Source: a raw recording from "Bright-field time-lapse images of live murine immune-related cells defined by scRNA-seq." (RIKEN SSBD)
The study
The depositors filmed single live mouse cells, then isolated each with an automated cell picker and assigned its type by single-cell RNA sequencing. One set covers three cell lines (T cell, leukemia, hematopoietic progenitor), apparently imaged as a mixture (inferred from the file name); the other covers primary CD4+ T, CD8+ T and B cells from blood.

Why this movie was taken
It is one of many recordings in a collection pairing label-free images of live cells with sequencing-defined types; it was not chosen for any event. This cell was assigned to the T cell line. Greyscale transmitted light, Nikon Ti2-E, 20x objective, one focal plane. There is no marker: brightness is optical contrast and depends on focus. 30 frames, 1 min apart, 0 to 29 min, none dropped or averaged. The field is a 32 x 32 µm crop, enlarged 4x from 100 x 100 pixels (0.08 µm per pixel as shown; true sampling 0.32 µm), with fixed contrast. The crop appears re-centred on the cell in each frame (inferred), so travel cannot be read. No treatment or control is recorded; medium, temperature and substrate are unknown.

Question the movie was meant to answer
What do the outline, size and internal texture of this cell look like in bright field, and do they change over 29 min?

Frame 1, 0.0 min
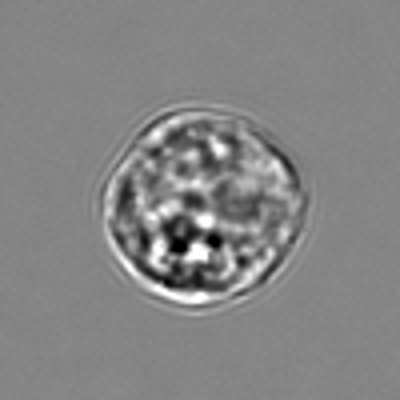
The T-line cell rests as a nearly round, suspended-looking lymphocyte, its shape probably set by cortical actomyosin tension pulling the membrane against the cytoplasm's pressure. It spans about 15-16 µm, roughly twice the 7.4 µm implied by the mean volume of fresh human blood T cells (209 µm³; PMC10225623), as expected for a proliferating line that keeps building protein and membrane. The outline is smooth, with slightly flattened stretches and a blunt corner on one flank, and no uropod, broad lamellipodium or bleb, so the cell is neither polarized for crawling nor visibly dying.

In lymphocytes a large nucleus usually fills most of the cell, squeezing mitochondria, Golgi, endosomes and lipid droplets into a thin rim and a pocket beside the centrosome. Here, strongly refracting granules cluster toward one side, perhaps vesicles or lipid droplets in such a pocket, while a smoother, greyer area roughly a third of the way round the cell could be part of the nucleus. Without a marker neither is certain, and a granule can look dark or bright depending on its height relative to focus.

No stimulus is recorded, so the movie probes the cell's baseline: whether its cortex holds this shape and volume, and how its organelles rearrange over 29 min. One frame cannot show whether it is cycling or activated.

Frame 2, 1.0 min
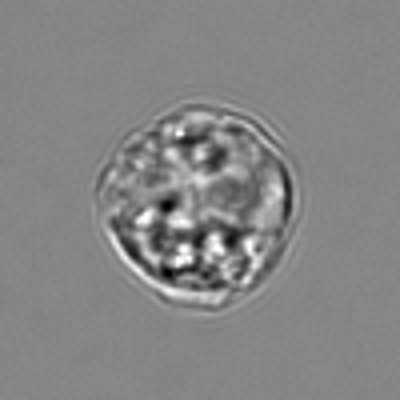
The T cell is remodelling its cortex within a minute while holding its size, still about 15-16 µm across. The blunt corner on one flank has rounded off, and a low, clear ledge roughly 5 µm wide now lies outside the rim beside the granule-rich side. The ledge holds no visible granules, so it could be a shallow bleb, where membrane lifts off a locally weakened cortex, or a small actin-driven ruffle; one frame cannot separate them. Either would fit a cortex whose actin and myosin turn over within seconds to minutes, as in other lymphocytes.

Inside, the granules have reshuffled and the compact cluster has broken into several smaller groups, yet most of the strong contrast stays in the same half. Motor transport, cytoplasmic flow or a slight roll of the cell could do this, and some bright-dark changes may only reflect height. The smooth grey area keeps its place about a third of the way round from the granules, arguing against a large in-plane rotation.

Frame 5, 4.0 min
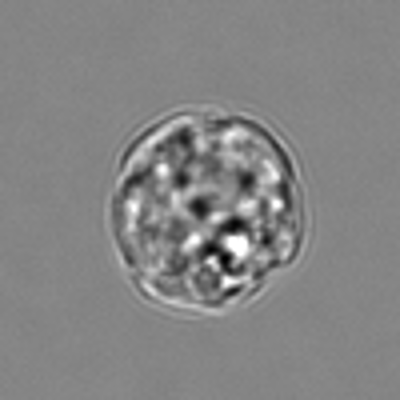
The T cell keeps shifting where its surface bulges while its overall size holds at about 15-16 µm. The clear ledge seen earlier is replaced within a minute by a broader lobe that contains granular cytoplasm. A shallow clear bulge then appears on the opposite side by 3 min, and by 4 min a sharp notch separates two lobes beside the granule-rich pocket. Low, rounded swellings bounded by notches and lasting a minute or two now favour shallow blebbing, in which pressure inflates membrane within about 10-30 s and new cortex draws it back over 1-2 min (PMC4632591). Frames a minute apart catch only parts of such a cycle, so ruffling or slight rolling remains possible. No stable front forms, and the steady size argues against the shrinkage of apoptosis.

Inside, the granules gather into a tighter, strongly refracting cluster by 3 min that persists at 4 min, about 45° further round the cell than at the start. They may have been drawn toward the centrosome, but a tilt could also carry them. The smooth grey area is now harder to make out, with granules nearby, so the nucleus may have shifted or the cell tilted, which weakens the earlier case for a fixed orientation.

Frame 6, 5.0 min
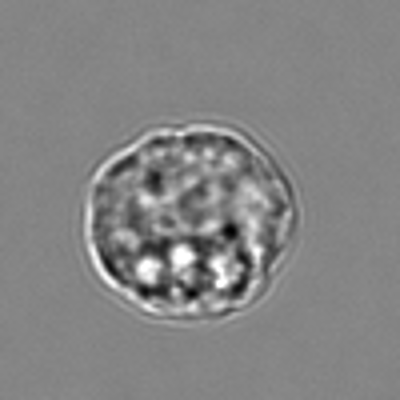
The T cell redistributes its contents while keeping its volume roughly steady. It is slightly wider along one axis and shorter along the other, about 17 by 15.5 µm, so its cortex is changing shape with no clear swelling or shrinkage. The sharp notch has softened within a minute, leaving a thin, clear crescent beside it on the adjoining flank. This fits a shallow bleb being reshaped as cortex reassembles beneath it, though an overlapping membrane fold is possible.

Inside, the compact granule cluster has given way to three strongly refracting groups in a band about 8-9 µm wide, still within the same half. The rest of the cell now has finer, weaker texture, probably including the nucleus, with organelles crowded to one side. Motor transport or cytoplasmic flow could spread the granules, but a small roll could too. The rim has also brightened along much of the cell, suggesting a height or focus change, so the brighter granules need not be new or larger.

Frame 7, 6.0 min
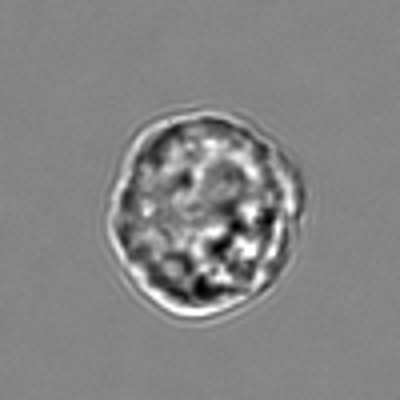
The T cell is still remodelling its cortex without a clear change in size. Its longer axis has turned by roughly a quarter-turn within a minute, to about 16.5 by 15.5 µm. The thin crescent beside the former notch has given way to a clear lobe, about 5-6 µm long and just over 1 µm deep, with a cleft separating it from a thinner pocket along the same flank. A strong line behind the lobe continues the main cell contour, and no granules lie beyond it. This fits a bleb whose membrane has lifted off a cortex left behind, though a ruffle or fold seen edge-on remains possible.

Inside, the three-group band has broken into patches shifted toward the blebbing flank. Some weaker central features seem to keep their spacing, so organelle movement or local flow probably contributes, rather than simple whole-cell rotation. Refocusing could also have dimmed the granule group farthest from that flank. A smooth rounded area about 3.5-4 µm wide looks clearer, perhaps part of the nucleus.

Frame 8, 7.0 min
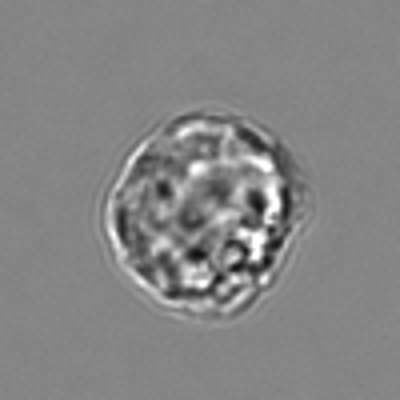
The T cell is moving its cortical weak spots around the surface while its size stays near 16-17 µm. The clear lobe of a minute ago is now a faint, blunt cone, and the thinner pocket below it has merged into a straighter contour. Meanwhile a shallow clear strip, about 1 µm deep, has appeared along the neighbouring edge, and a small one near the granule-rich end. The pocket's loss fits a bleb being drawn back as actin and myosin reassemble beneath it. The lobe itself has not clearly retracted: its weak edge could mean it thinned or left focus.

The strongly refracting granules now lie in an arc beneath the blebbing flank, including a ring-like body about 2.5 µm across, perhaps a large vesicle or droplet. They partly border a smoother grey region, now about 6-7 µm wide with darker patches inside. That arrangement modestly supports a nucleus with organelles crowded around it, though a tilt or refocusing could also have exposed it.

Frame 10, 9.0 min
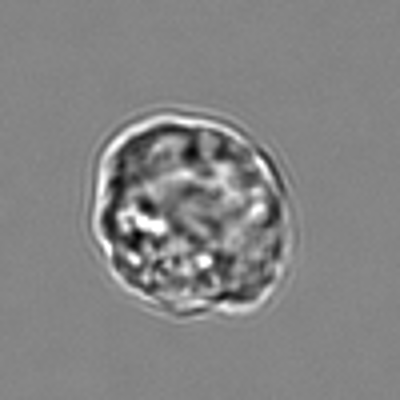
The T cell has moved its strongest-refracting contents to a different flank while its cortex keeps reshaping and shows no obvious loss of volume. At 8 min the granules still sit near the earlier blebbing flank, but by 9 min the brightest group lies about 8 µm away across the cell. No simple in-plane turn lines up the two patterns, and the rim brightens by about a third in the same minute. A tilt or change in height that brings different granules into focus is therefore likelier than a flat roll, perhaps added to motor transport and cytoplasmic flow. A smooth grey area about 6 µm wide shows again near the centre after blurring at 8 min, consistent with a nucleus, and the ring-like body can no longer be followed.

At the surface, the faint cone has become a rounded shoulder above a shallow indentation at 8 min, and that flank is smoothly convex by 9 min, as expected if cortex reassembles beneath a bleb. A new notch now separates two low lobes near the remaining granules, and the cell is longer, roughly 17-18 by 15 µm, but no stable front has formed.

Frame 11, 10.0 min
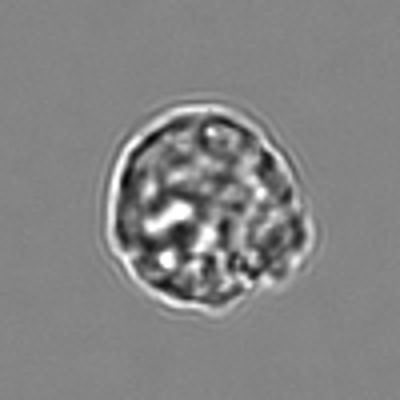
The T cell now pushes organelle-containing cytoplasm into a surface lobe while its overall size holds near 16.5-17 µm. The lower lobe bounding the 9 min notch appears to have become a more prominent bulge, about 6-7 µm across its base and 1.5-2 µm high, with a deeper notch at one side. Unlike the earlier clear blebs, it is filled with fine granular texture, so cortical contraction has probably driven cytoplasm and small organelles in with the membrane. It could also be an early protrusion or rear-like bulge, but one frame does not establish polarity. Elsewhere the cortex is smoothly convex.

The notch and some granules shift the same way around the cell, fitting a small roll. The elongated granule group stays in the same sector but turns by much more and lies deeper, so local transport or flow probably contributes. The smooth central area is broken by texture, perhaps from granules overlying the nucleus or refocusing. A rounded body about 3 µm wide, possibly a vacuole, appears near the opposite cortex.

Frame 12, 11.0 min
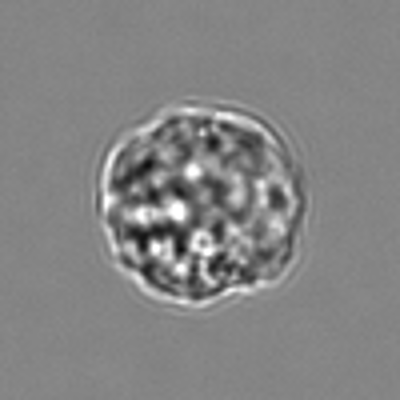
The T cell partly draws in its organelle-filled lobe and returns to a rounder shape, about 16 µm across. The lobe is now a low, broad swelling that still holds fine granular texture, and its deep notch has become a shallow dent. This fits cortex reassembling under a bleb and pulling it back with its contents, and the loss within a minute weakens the idea of an early front or rear. On the opposite flank, a new shallow indentation separates two gentle bulges, and the nearby rim is more scalloped, so contraction is probably uneven around the cortex.

The strongest granules and the finer texture opposite them turn together by about 10-12°, the other way from the small shift of the minute before. That is a slight roll of the whole cell, too small to carry the granules out of their sector. The elongated group now looks like two bodies in a row, and a ring about 1.5-2 µm wide, perhaps a vesicle or droplet, lies where a compact granule was. Local transport could do this, but small height changes could too. The possible vacuole has lost its outline, so its identity stays doubtful.

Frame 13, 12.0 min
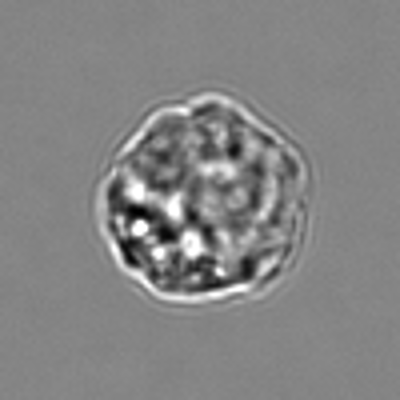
The T cell rolls slightly as a body while its cortex continues to deform. Several granules, a dark spot and the shallow indentation between two bulges all advance the same way around the cell by roughly 15-25°, so in-plane rotation explains much of this minute's apparent organelle movement. The outline stays near 16.5 µm across but becomes more angular.

Rotation cannot explain everything. The indentation has sharpened into a notch beside a more prominent bulge, while the dent beside the old organelle-filled lobe has smoothed. A thin, clear space also lies between two contours along the neighbouring flank, perhaps a shallow bleb or membrane fold. These changes fit local differences in cortical tension.

The ring-like body can still be followed, but its centre has nearly filled with light, so a height change is likelier than new contents. A smoother area about 6 µm wide, with rounded internal features, is clearer beside the granules, modestly supporting an off-centre nucleus.

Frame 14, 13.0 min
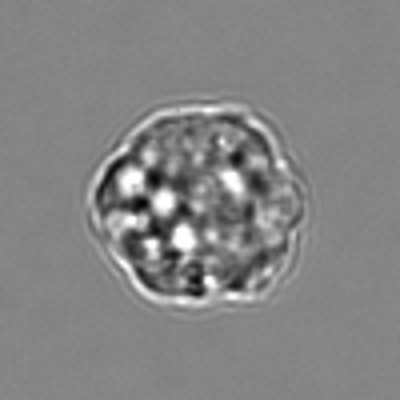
The T cell reshapes its surface again as it rolls slightly. Most of the strong granules and the dark spot keep their neighbours and advance around the cell by roughly 10°, so the granule cluster is carried largely as a unit this minute. The notch and bulge sharpened at 12 min have flattened into a smooth contour, as expected if new cortex draws a shallow bleb back in.

On the neighbouring flank, the thin space between two contours has given way to a rounded lobe about 5 µm across and 1-1.5 µm high, bounded by dents and holding faint texture. This favours a bleb filling with cytoplasm over a simple fold. The cell still spans about 16-17 µm, with no lasting front.

The ring-like body now has a solid bright centre, and a pale arc near the middle has become a compact bright body. Several granules look broader too, so height or focus probably contributes. The smooth area beside them is less distinct, leaving the nucleus uncertain.

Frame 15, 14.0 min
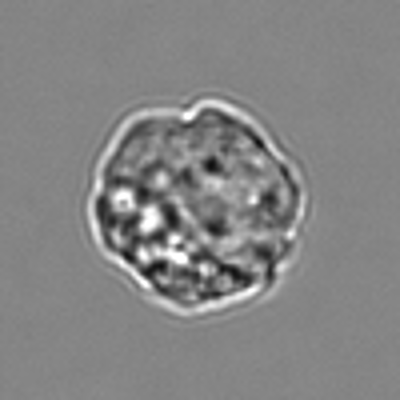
The T cell now shows its clearest separation into a granule-rich pocket and a smoother compartment, strengthening the case for an off-centre nucleus. A fine pale boundary about 6 µm long runs between them. The smooth side, roughly 8 µm deep from that boundary to the cortex, holds two compact dark spots that could be nucleoli. Organelles overlying or beneath the nucleus may have made it seem only about 6 µm wide earlier.

The roll of the last few minutes stops here: the granule pocket holds its place or slips back by less than 10°, and the texture opposite cannot be matched by a turn. A large bright body on that side has faded, and some lower granules appear as smaller pieces. A slight tilt or height change probably helped reveal the nucleus, so sudden organelle sorting is not required.

At the cortex, the rounded lobe has merged into a smooth flank, while a sharp notch now bounds a low bulge elsewhere, consistent with continued shallow blebbing. The cell spans about 16-18 µm, its outline area some 9% larger than a minute ago, which a height change could also produce.

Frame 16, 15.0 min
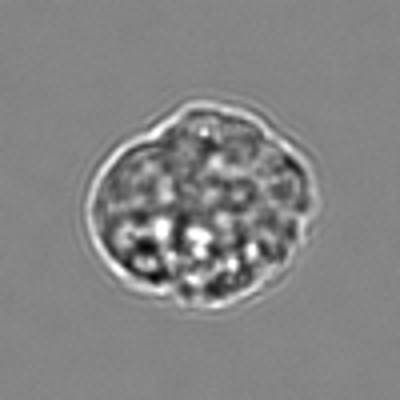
The T cell now rolls back the other way as its cortex bulges in a new pattern. Several strong granules, the dark gap between them and the surface notch all turn roughly 20-30° around the cell, against the direction of 11-13 min, carrying the granule-rich pocket along. The cell is therefore rocking rather than rolling steadily. Uneven cortical contraction, a loose hold on the substrate or movement of the medium could each do this. The notch has opened into a shallow shoulder beside a broad lobe, about 9 µm across its base, that contains fine texture and a compact bright granule. Contraction elsewhere probably drives cytoplasm into this weaker stretch. A sharper notch now bounds another swelling near the granules, and the cell is longer, about 18.5 by 16.5 µm, which alone does not show growth or polarity.

The pale boundary has vanished and mottled bodies cross the smoother compartment, so in-plane rolling is not the whole story. Tilt or a height change probably brings organelles above or below the nucleus into focus. The ring-like granule has also become a faint arc. The candidate nucleoli cannot be followed as a pair, so the nucleus is again less certain.

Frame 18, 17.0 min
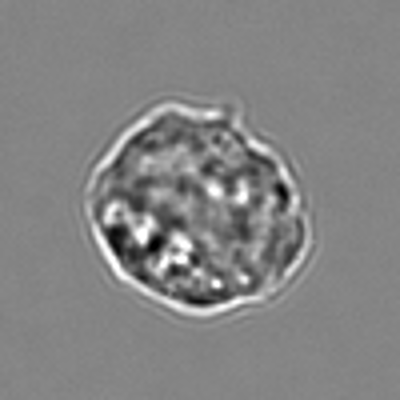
The T cell is drawing in one lobe and raising another as its slow roll reverses again. Two of the strongest granule groups and the dark gap between them turn roughly 5-15° per minute, back in the direction of 11-13 min, carrying the pocket along. The broad lobe blends into a blunt, rounded apex at 16 min. By 17 min a shallow hollow lies there, ending in a tiny knob about 1 µm across. Uneven cortical contraction could gather excess membrane this way, but a small bleb is also possible.

Elsewhere, a thin, clear pocket at 16 min becomes a low lobe about 6 µm long by 17 min. A faint inner contour and the lack of bright granules fit membrane lifting off the old cortex, with cytoplasm entering. The cell stays near 17-18 µm across, with no lasting front.

Two bright bodies appear near the centre within the last minute while a rod-like one vanishes, so tilt or height probably contributes. A smoother area between them and the main granules may be nucleus, still without a clear boundary.

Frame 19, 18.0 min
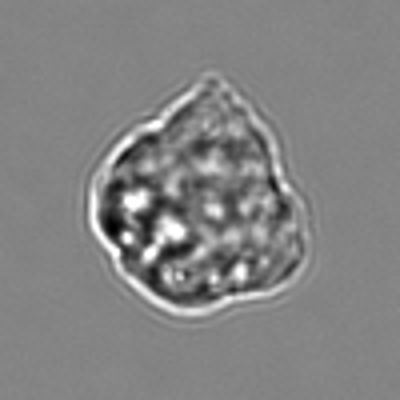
The T cell now makes its strongest departure from a round shape. The hollow and tiny knob of a minute ago have been replaced by a cone about 9 µm across its base and 4-5 µm high, stretching the cell to about 19-20 by 17 µm. Fine texture but no strong granules fill the cone, so cytoplasm has moved in. Its fairly straight flanks and narrow tip fit a simple rounded bleb poorly. Actin growth could be pushing outward, or a tip attached to the substrate could be holding the membrane as the body pulls away. The knob may therefore have been an early tip rather than gathered membrane, though it cannot be traced. An early front or rear is possible, but polarity would need it to persist.

The thin lobe on the adjoining flank is broader and now textured, supporting the idea of cytoplasm entering. The main granules turn roughly 15-20° further without entering the cone, so rolling continues. Their altered shapes and one fading central body also suggest tilt.

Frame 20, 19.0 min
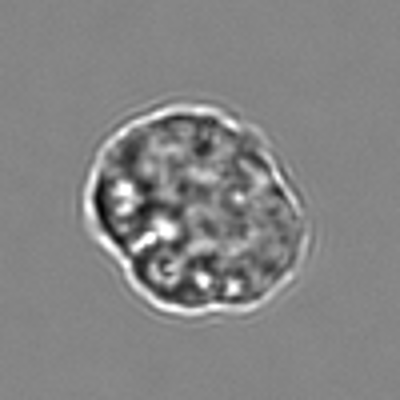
The T cell abandons its cone within a minute and becomes rounder, about 18 by 16.5 µm. The former tip is replaced by a broad, smooth curve, and the notch on one flank has gone, so cortical tension has probably drawn the membrane and cytoplasm back. An attached tip that let go could recoil as quickly, but no trailing thread is visible, and a tilt could foreshorten part of the cone. Its loss weakens the idea of an early front or rear. Where its other flank stood, a faint outer contour overlaps a stronger inner line, perhaps slack membrane folding or a new shallow bleb. The neighbouring textured lobe has merged into a rounder contour.

The main granules keep their order and stay in their pocket. Those near the lower notch swing about 15° relative to the rod-like body, while those on the other side barely turn, so the pocket deforms as well as rolls. A ring about 2.5 µm wide replaces several small bodies, possibly a vesicle coming into focus.

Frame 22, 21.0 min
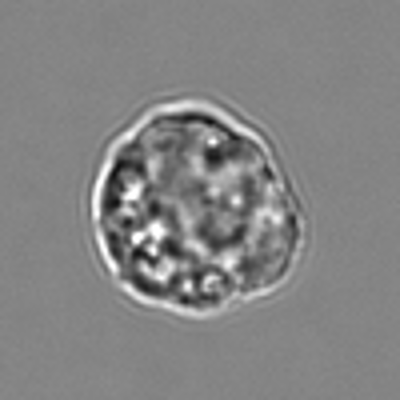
The T cell keeps blebbing, but its slow roll has weakened. The left-over fold beside the lost cone becomes a blunt corner at 20 min, about 6 µm across its base and 1.5-2 µm high, and is smoothed away by 21 min. That favours a bleb forming and being drawn back over slack membrane, though a brief actin-driven bulge is possible. Below it, a hollow flank at 20 min refills, and a finely textured lobe bounded by a notch lasts through both minutes, so cortical contraction probably shifts cytoplasm between neighbouring weak stretches. The cell stays near 17 µm across, with no lasting front.

The main granules barely turn up to 20 min and advance by about 8° in the next minute. The granules nearest the notch also slip 1-2 µm toward the pocket, pointing to local flow or transport. The rod-like body breaks into separate spots and a new ring appears, perhaps through height changes. A rounded grey area about 6 µm wide, edged by a pale curve, becomes clearer beside the pocket, again modestly supporting an off-centre nucleus.

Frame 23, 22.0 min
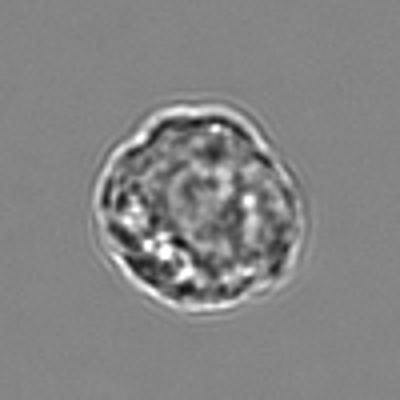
The T cell draws in one lobe and folds its surface elsewhere, while its granule pocket swings back the other way. The finely textured lobe beyond the notch shrinks to a low swelling with a thin, pale outer edge, consistent with cortex reassembling beneath a bleb. On the granule-rich flank the smooth rim now breaks into two overlapping contours with a narrow cleft between them, perhaps a membrane fold or the edge of a new shallow bleb. A shoulder also sharpens beside the far pole, so contraction remains uneven. The cell stays near 16.5 µm across, with no lasting front.

The main granule groups and the notch turn together by roughly 10-18°, against the direction of the preceding minutes, but the dark spot on the opposite side barely moves. The pocket and its cortex therefore probably shear past the rest, or the cell tilts as it turns. Tilt or refocusing would also explain why the ring vanishes and the granules beside the cleft dim. Near the centre, a pale arc about 5 µm long edges a grey, mottled area; it may be a nuclear boundary, but its changed position leaves that uncertain.

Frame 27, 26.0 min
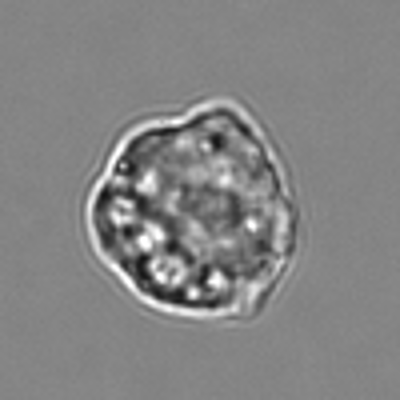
The T cell keeps blebbing, and its turning now reduces to small back-and-forth rocking of about 4-12° a minute. The granule pocket, the dark spot on the opposite side and a compact bright body therefore all stay in roughly the same sectors. The cleft beside the granules is gone by 23 min, consistent with a fold or shallow bleb being drawn in. The cell then passes from an angular shape with a domed pole to a rounder one.

By 26 min the domed pole has sharpened into a granule-poor cone, about 6-7 µm across its base and 2 µm high. A clear lobe, first a pale pocket at 25 min, extends along the adjoining flank. Its faint outer edge lies outside a stronger inner contour, favouring membrane lifting off old cortex. The cone could instead be an actin-driven bulge. The cell stays near 17 µm across, showing no overall shrinkage.

Granules switch between solid and ring-like forms in place, so height changes likely contribute. At 25 min a pale curve encloses a grey compartment about 6-7 µm wide that the strong granules skirt, strengthening the case for a nucleus, though its edge blurs by 26 min.

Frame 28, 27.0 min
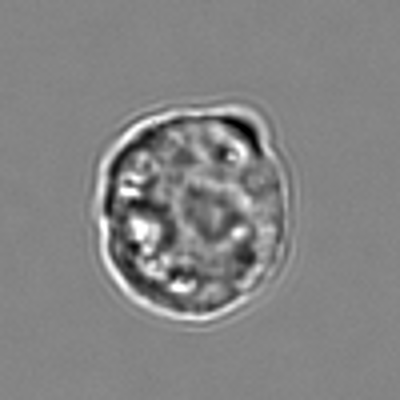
The T cell draws in most of its cone and the clear lobe beside it, becoming a smoother oval of about 15 by 17 µm. The cone is now a low, blunt shoulder with a sharp notch on one side. On the adjoining flank, the lobe's double contour has given way to an almost continuous curve over pale, finely textured cytoplasm. Both changes fit cortex reassembling and contracting under shallow blebs, and the cone's brief life again argues against a lasting front. The slightly narrower outline need not mean volume loss, since tilt can hide part of the cell.

The roll resumes: the main granule groups turn roughly 15-25° around the cell, but the dark spot and the compact bright body turn only about 10°. The pocket therefore deforms or shears as it turns, or the cell tilts. Some granules look merged, probably partly through height changes. The pale curve again encloses a mottled grey compartment, now about 5 µm wide, modestly supporting the nucleus.

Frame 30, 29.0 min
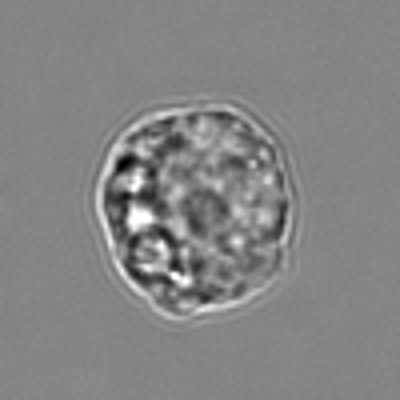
The T cell ends the movie still moving its weak stretches of cortex, with no lasting front. By 28 min the shoulder and notch left from the last cone are gone, but the far end beside the granules has drawn into a blunt point, and a separate lobe with a faint inner contour swells on the adjoining flank. By 29 min the point has shrunk to a low bulge about 5 µm wide and the lobe is flatter, consistent with cortex reassembling under blebs. The cell is about 15.5 by 17 µm, close to its starting size, so apoptotic shrinkage remains unsupported.

The granule pocket stays on the same side, so the roll has largely stalled. A ring about 4 µm wide appears in it within the last minute, perhaps a vacuole or a granule cluster; as the rim also softens, a height change could have revealed it. The pale nuclear curve has broken up around a dark area under 4 µm wide. My earlier 5-7 µm compartment was probably too small for a whole nucleus here; it may be only part of one.

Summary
A lymphocyte rounds up when its actomyosin cortex contracts against cytoplasmic pressure; where the cortex weakens, membrane bulges until new cortex pulls it back. In other cells a bleb expands in 10-30 s and retracts over 1-2 min (PMC4632591), so frames a minute apart catch only parts of each cycle. This T-line cell starts smooth and round at 0 min, then appears to repeat that cycle throughout. Clear ledges and lobes form from 1 to 7 min, some leaving an inner contour that fits detached cortex. Texture-filled lobes at 10 and 13 min suggest that cytoplasm follows the membrane. The strongest deformation, a 4-5 µm cone at 18 min, is gone by 19 min. A smaller cone at 26 min is mostly drawn in by 27 min, and low bulges persist at 29 min. No lasting front or uropod forms.

The strong granules change sectors early, and no steady turn can be followed before 10 min. They then stay grouped in a pocket that rocks: about 40° one way from 10 to 13 min, some 20-30° back by 15 min, forward again in smaller steps to 21 min, then alternating swings of up to about 20°. Rolling carries much of this motion, with transport, local flow and tilt probably adding to it. The nucleus is never securely outlined.

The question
The movie answers this partly. The outline is clear: nearly round at 0 min, lobed at 13 min, asymmetric and notched at 19 min, and a slightly angular oval at 29 min, with the cone at 18 min as the extreme. It changes within single minutes. The cell is about 15-16 µm across at first, usually 15-18 µm, briefly 19-20 µm along the cone, and about 15 by 17 µm at the end. Its outline area is some 13-20% larger at 14-21 min than over the first 9 min, then partly falls back. The rim brightens in step, so spreading or swelling cannot be told from a change in height or focus, and volume cannot be measured from one plane. Internal texture is coarse in the granule-rich region and finer elsewhere, and it changes throughout (compare 7, 13 and 29 min). Real rearrangement cannot be fully separated from rolling or refocusing, and organelle identities remain unknown.

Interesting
1. The cell deforms continually without polarizing. Two other cells of the line, filmed the same way, also keep changing lobes and notches, whereas one progenitor starts jagged but is smooth and round by about 9 min. Continual reshaping may therefore be usual for this line under these conditions, though stress from handling or light is not excluded. I am fairly sure of the shape changes, moderately sure of blebbing, and unsure of the cause. Membrane and F-actin reporters, myosin or ROCK inhibition, faster frames, and varied light doses and adhesive coatings would test it.

2. The granule pocket holds together while rocking, yet the opposite side turns less at 27 min (about 8° against 20°) and perhaps at 22 min. The pocket may be anchored near the centrosome and shear past other contents, though tilt could mimic this. Confidence is low to moderate. Fast 3D imaging of centrosome, nucleus and cell surface would separate these.

3. Ring-like bodies appear at 7, 19 and 29 min, the last about 4 µm wide. They could be vacuoles, lipid droplets, granule clusters or defocused granules, and need not be the same body. Confidence in a real vacuole is low. Focus stacks with lipid-droplet, lysosomal and fluid-uptake dyes would identify them.

